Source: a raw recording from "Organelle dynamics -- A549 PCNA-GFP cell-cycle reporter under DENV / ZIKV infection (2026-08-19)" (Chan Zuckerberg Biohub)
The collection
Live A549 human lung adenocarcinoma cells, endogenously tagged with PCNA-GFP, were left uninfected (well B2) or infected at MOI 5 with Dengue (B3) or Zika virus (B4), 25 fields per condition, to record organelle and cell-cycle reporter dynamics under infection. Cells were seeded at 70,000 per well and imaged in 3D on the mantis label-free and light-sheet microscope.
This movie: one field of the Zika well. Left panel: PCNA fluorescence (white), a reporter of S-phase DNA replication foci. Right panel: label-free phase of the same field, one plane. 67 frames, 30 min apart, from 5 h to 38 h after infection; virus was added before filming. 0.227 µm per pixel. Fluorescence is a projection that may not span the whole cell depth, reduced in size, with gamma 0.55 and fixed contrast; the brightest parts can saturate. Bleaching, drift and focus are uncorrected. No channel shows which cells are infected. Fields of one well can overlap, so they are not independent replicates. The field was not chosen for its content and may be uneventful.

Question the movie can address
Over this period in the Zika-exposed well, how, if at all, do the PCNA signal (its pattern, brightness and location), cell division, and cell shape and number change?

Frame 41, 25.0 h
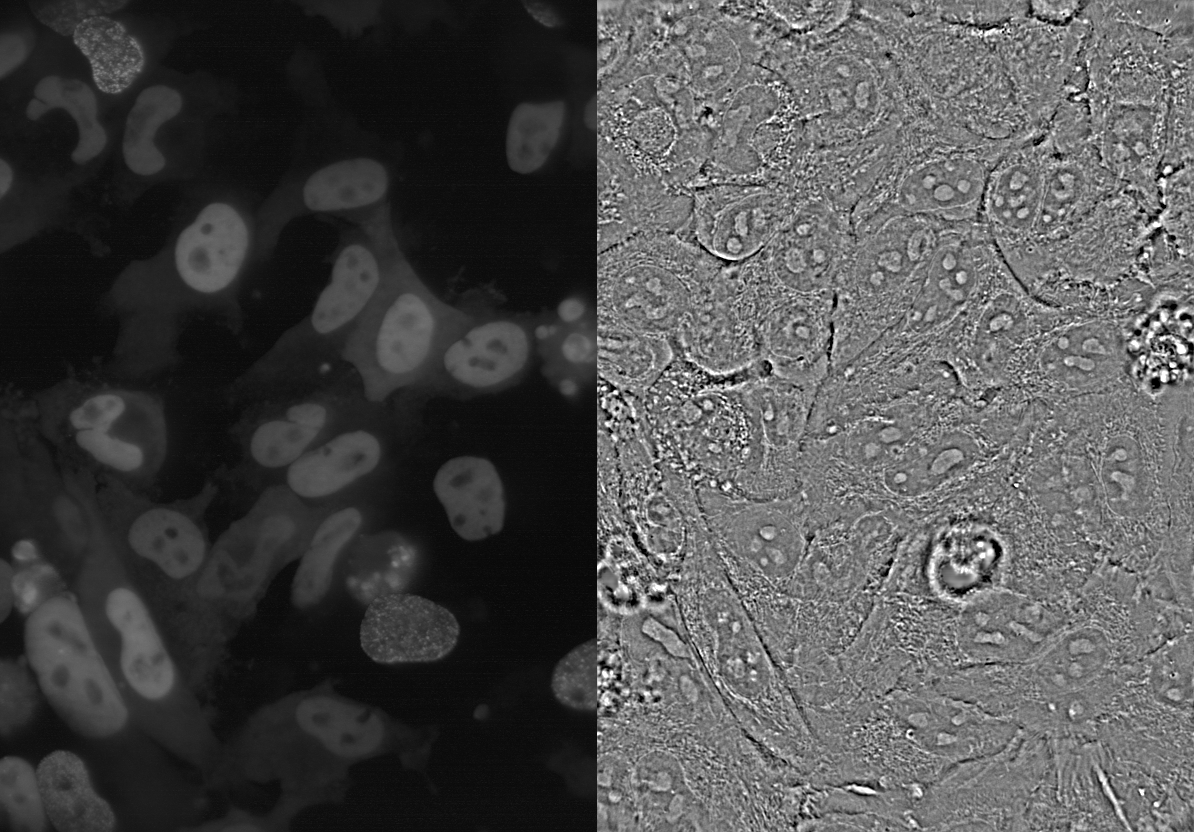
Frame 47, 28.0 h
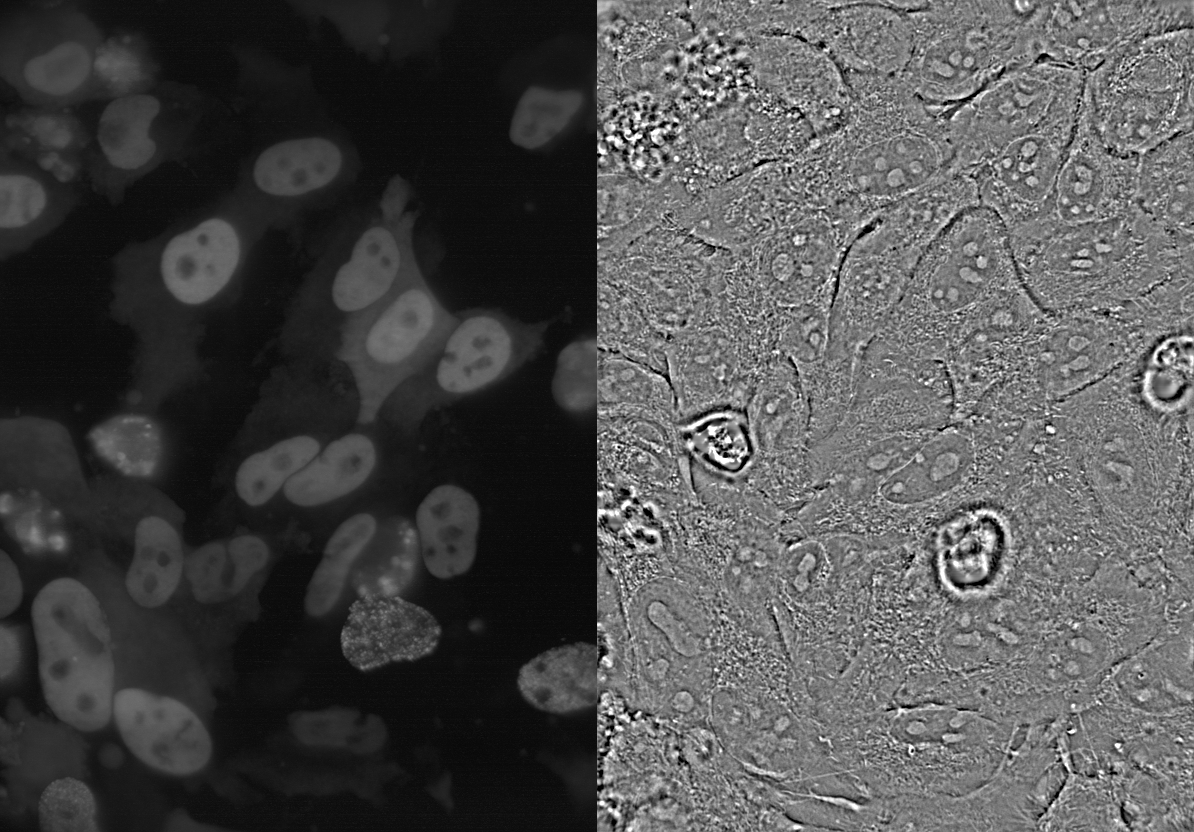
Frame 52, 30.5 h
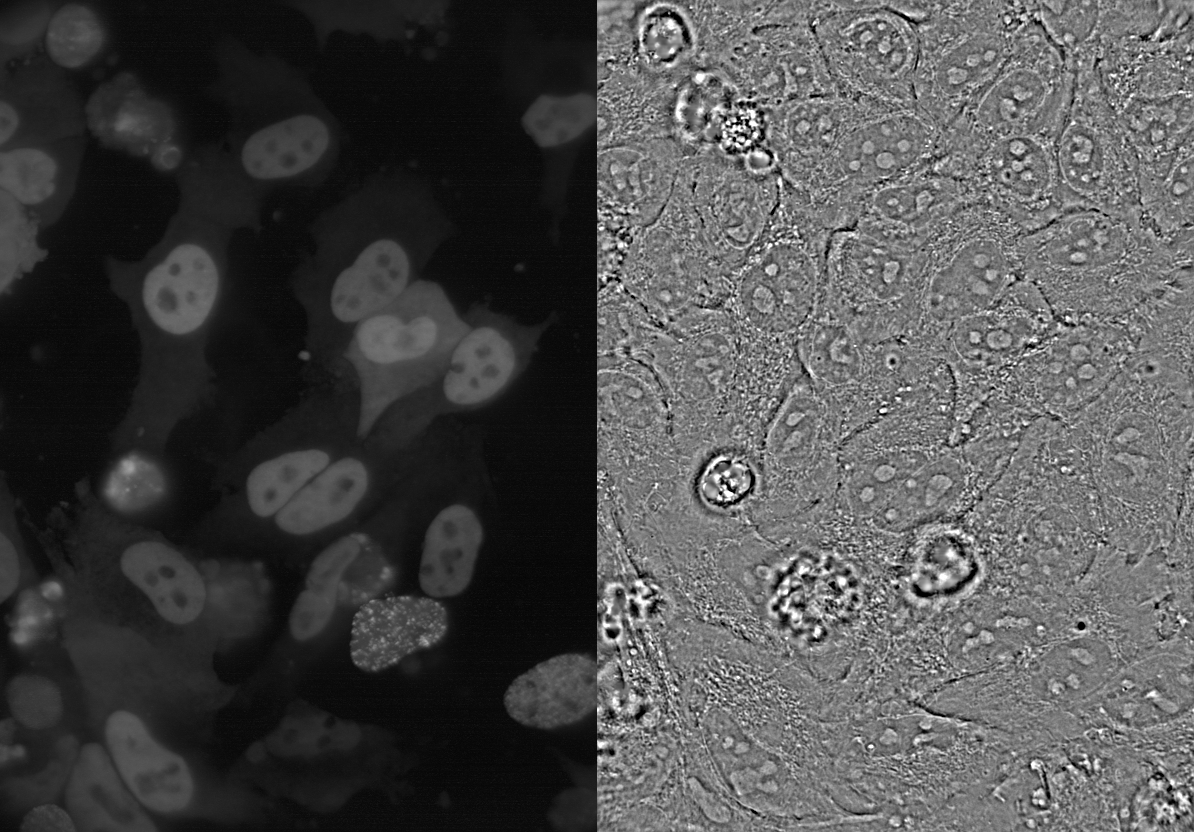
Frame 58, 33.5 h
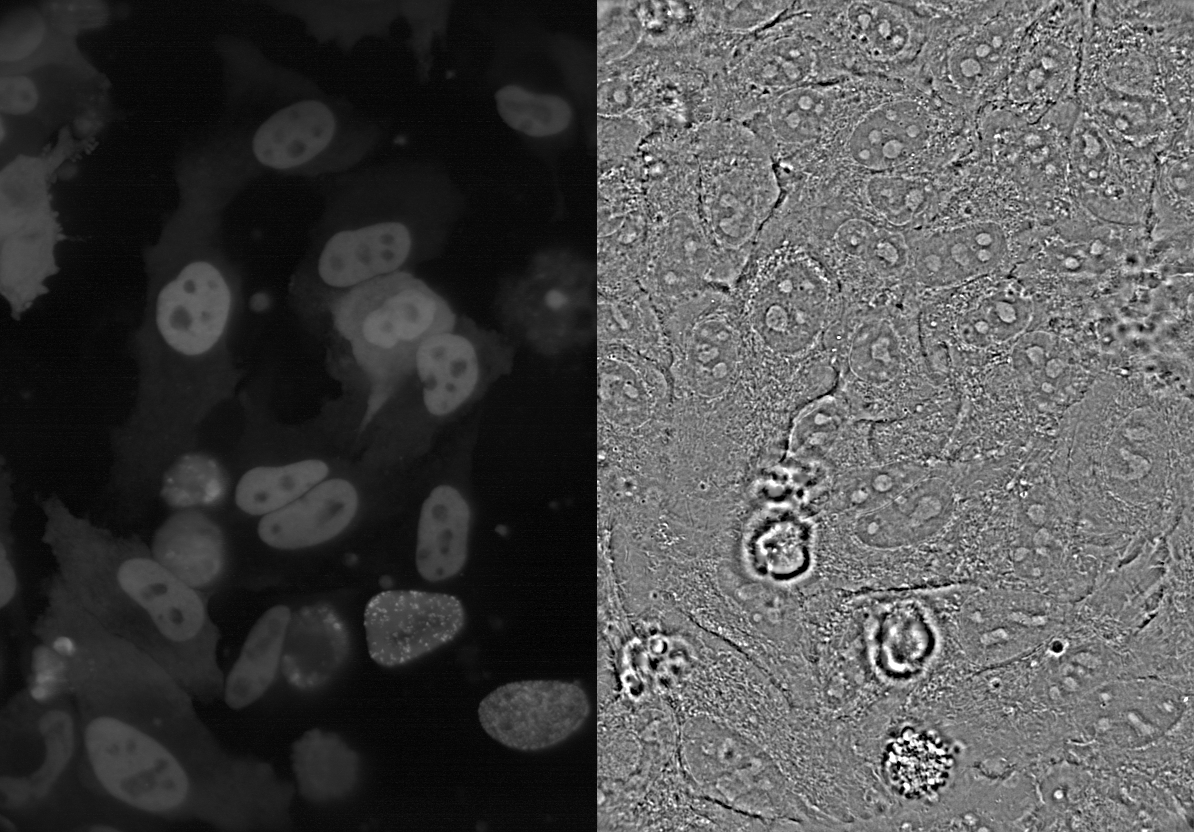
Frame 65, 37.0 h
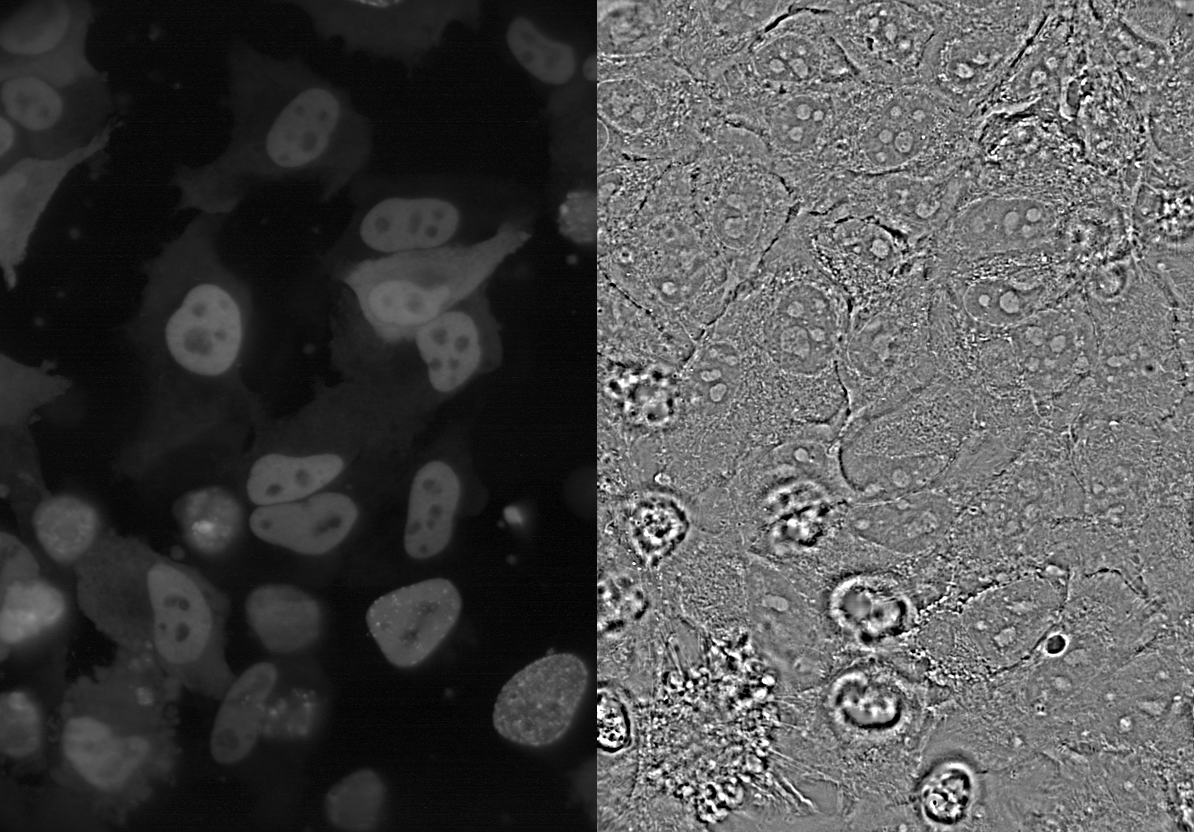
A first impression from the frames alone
The first corpse becomes coupled to a living neighbour and its nucleus bends around it, suggesting engulfment by an epithelial cell. Seen: the phase-bright sphere with patchy PCNA granules wanders until about 24 h. From 24.5 h it stays against one elongated, PCNA-dim nucleus, and the two shift together for the remaining 13 h or so. At about 30.5-33 h the nucleus is concave toward the corpse and PCNA granules line the far side of a dark round body. Known: epithelial cells can engulf apoptotic neighbours. Inference: the corpse may sit in a large phagosome that presses on the host nucleus. The granules persist for over a day after death, so digestion would be slow. In an infected well, corpse uptake could also carry virus or viral RNA into a surviving cell. The notes mention engulfment only as an option at 16.5 h and do not follow the later pairing.

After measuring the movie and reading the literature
A dead cell travels with a living neighbour
In a Zika-exposed well, the remains of one dead cell settled beside one living cell at about 24 hours and moved over 40 µm with it during the next 13 hours, but the images cannot show whether it was swallowed or merely stuck to its surface, and the reported bending of the neighbour's nucleus is small and brief.

What decides engulfment, depth and membrane, cannot be tested in one projection and one phase plane, and two tests came out against the first reader: the nucleus is not concave at most of the claimed times, and host cytosol around the corpse is no more evident after pairing than before.

A cell that blebbed apart at 12.5 h left a round, phase-bright corpse with PCNA granules. Its coupling to a neighbour is real, in this one corpse. At 16.5-22.5 h it lay 24-36 µm from the elongated nucleus and moved independently. From 24.5 h it stayed within 2-15 µm, and to 37.5 h the nucleus travelled 42 µm and the corpse 49 µm the same way, while an S-phase nucleus that the corpse also touched moved 3 µm. Stage drift would have moved both. The link is loose: by the hour the corpse shifts up to about 10 µm against the nucleus, and it overlaps it in projection at 29.5, 32.5 and 37.5 h. These positions are hand-read.

The bending is weak. The corpse-facing edge was concave by 0.9-1.5 µm at 24.5-29.5 h (at most 0.5 µm before), nearly straight at 30.5 h, and convex in six measured frames from 31.5 to 36.5 h; the one strong late value was a tracing error on the overlapping corpse. Projection overlap could have produced the appearance at 30.5-33 h. The S-phase nucleus also looks dented, so denting does not mark a host. The granular rim existed before pairing.

A second corpse stayed 8-22 µm from one nucleus for 8.5 h but swung around it in half-hour steps of up to 21 µm, with a step correlation of only 0.18. Lingering beside a nucleus therefore needs no uptake. Of two corpses tracked, one shows long shared travel; the other's nucleus moved only 12 µm, so it is a weak contrast. I favour tethering to the cell surface (about 55%) over partial or full engulfment (about 40%).

No other film opened shows a confirmed repeat. One field of the same well has a possible 6 h pairing; sampled frames of three uninfected films show no long-lived corpses, so nothing specific to infection can be claimed.

There is no source paper. Uptake of dead neighbours by non-professional cells is established (PMC6695441, PMC6796833, PMC7448217), and breakdown lasting over a day is described for entosis (PMC5624876). PMC6695441 requires a crescent host nucleus, which is not met here. What is left is one example of a familiar type in a Zika-exposed well; carriage of virus by the corpse is speculation.

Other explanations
1. Engulfment, about 40%: for and against as above. No depth, membrane or phagosome test is possible here.
2. Coincidence, drift or shared flow, about 5%. Against: the touched S-phase nucleus moved 3 µm while the pair moved 42-49 µm. For: only one track, and short-term coupling is weak.
3. Entosis of a live cell: very unlikely (below 1%), because the cell blebbed apart at 12.5 h, about 12 h before pairing.
4. For the bending only: projection overlap plus a nucleus already elongated and slightly curved explains the claimed 30.5-33 h frames. The mild concavity at 24.5-29.5 h fits contact pressure from inside or outside the cell.
5. Infection-specific uptake or carriage of virus: untested; no infection label and no comparable control corpses.

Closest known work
Nearest opened: PMC6695441 (passages): 21 normal cell lines engulf dead cells of their own line; a cell-in-cell counted only if a round cell was fully engulfed and the host nucleus was pressed into a crescent. Same: living neighbour and round dead cell. Differs: two-colour labels, normal lines, no virus; here that criterion is not met.
PMC6796833 (passages opened): live NIH3T3 cells engulf apoptotic peers, and necroptotic and pyroptotic ones more efficiently. Differs: mouse fibroblasts, induced deaths, no virus.
PMC7448217 (passages opened): airway epithelial cells ingest apoptotic cells, inhibited by VEGF. Same: airway epithelium. Differs: no virus, no tracking of one corpse in the passages read.
PMC5624876 (passages opened): time-lapse of entosis in A431 and MCF7; crescent host nucleus, inner cell degraded in 9 of 13, last stage over 24 h. Differs: live inner cell, and proof by electron microscopy.
PMC7864402 (opening only): cell cycle and non-professional phagocytosis of dead cells in normal lines.
What is left as new: only the setting, one long-followed corpse and neighbour in a Zika-exposed A549 well. Searches on virus or Zika with epithelial corpse uptake gave no match, but were limited.

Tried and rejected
Automatic corpse tracking from phase texture slipped in several frames (251,700 instead of about 222,742 in the last) and was replaced by hand-read positions. Threshold segmentation of the nucleus leaked into the corpse and was not used for shape. Edge tracing at frame 56 was discarded for overlap. Whole-image phase correlation mixes field shift with cell movement, so a near-static nucleus served as reference. The cytosol-ring test did not separate paired from unpaired times and was dropped as support. Granule fading was not taken as digestion, since focus and bleaching are uncorrected. A dark lumen beside a crescent nucleus in B4_0046 does not look like a corpse; it shows that a clear crescent can be seen in such data.

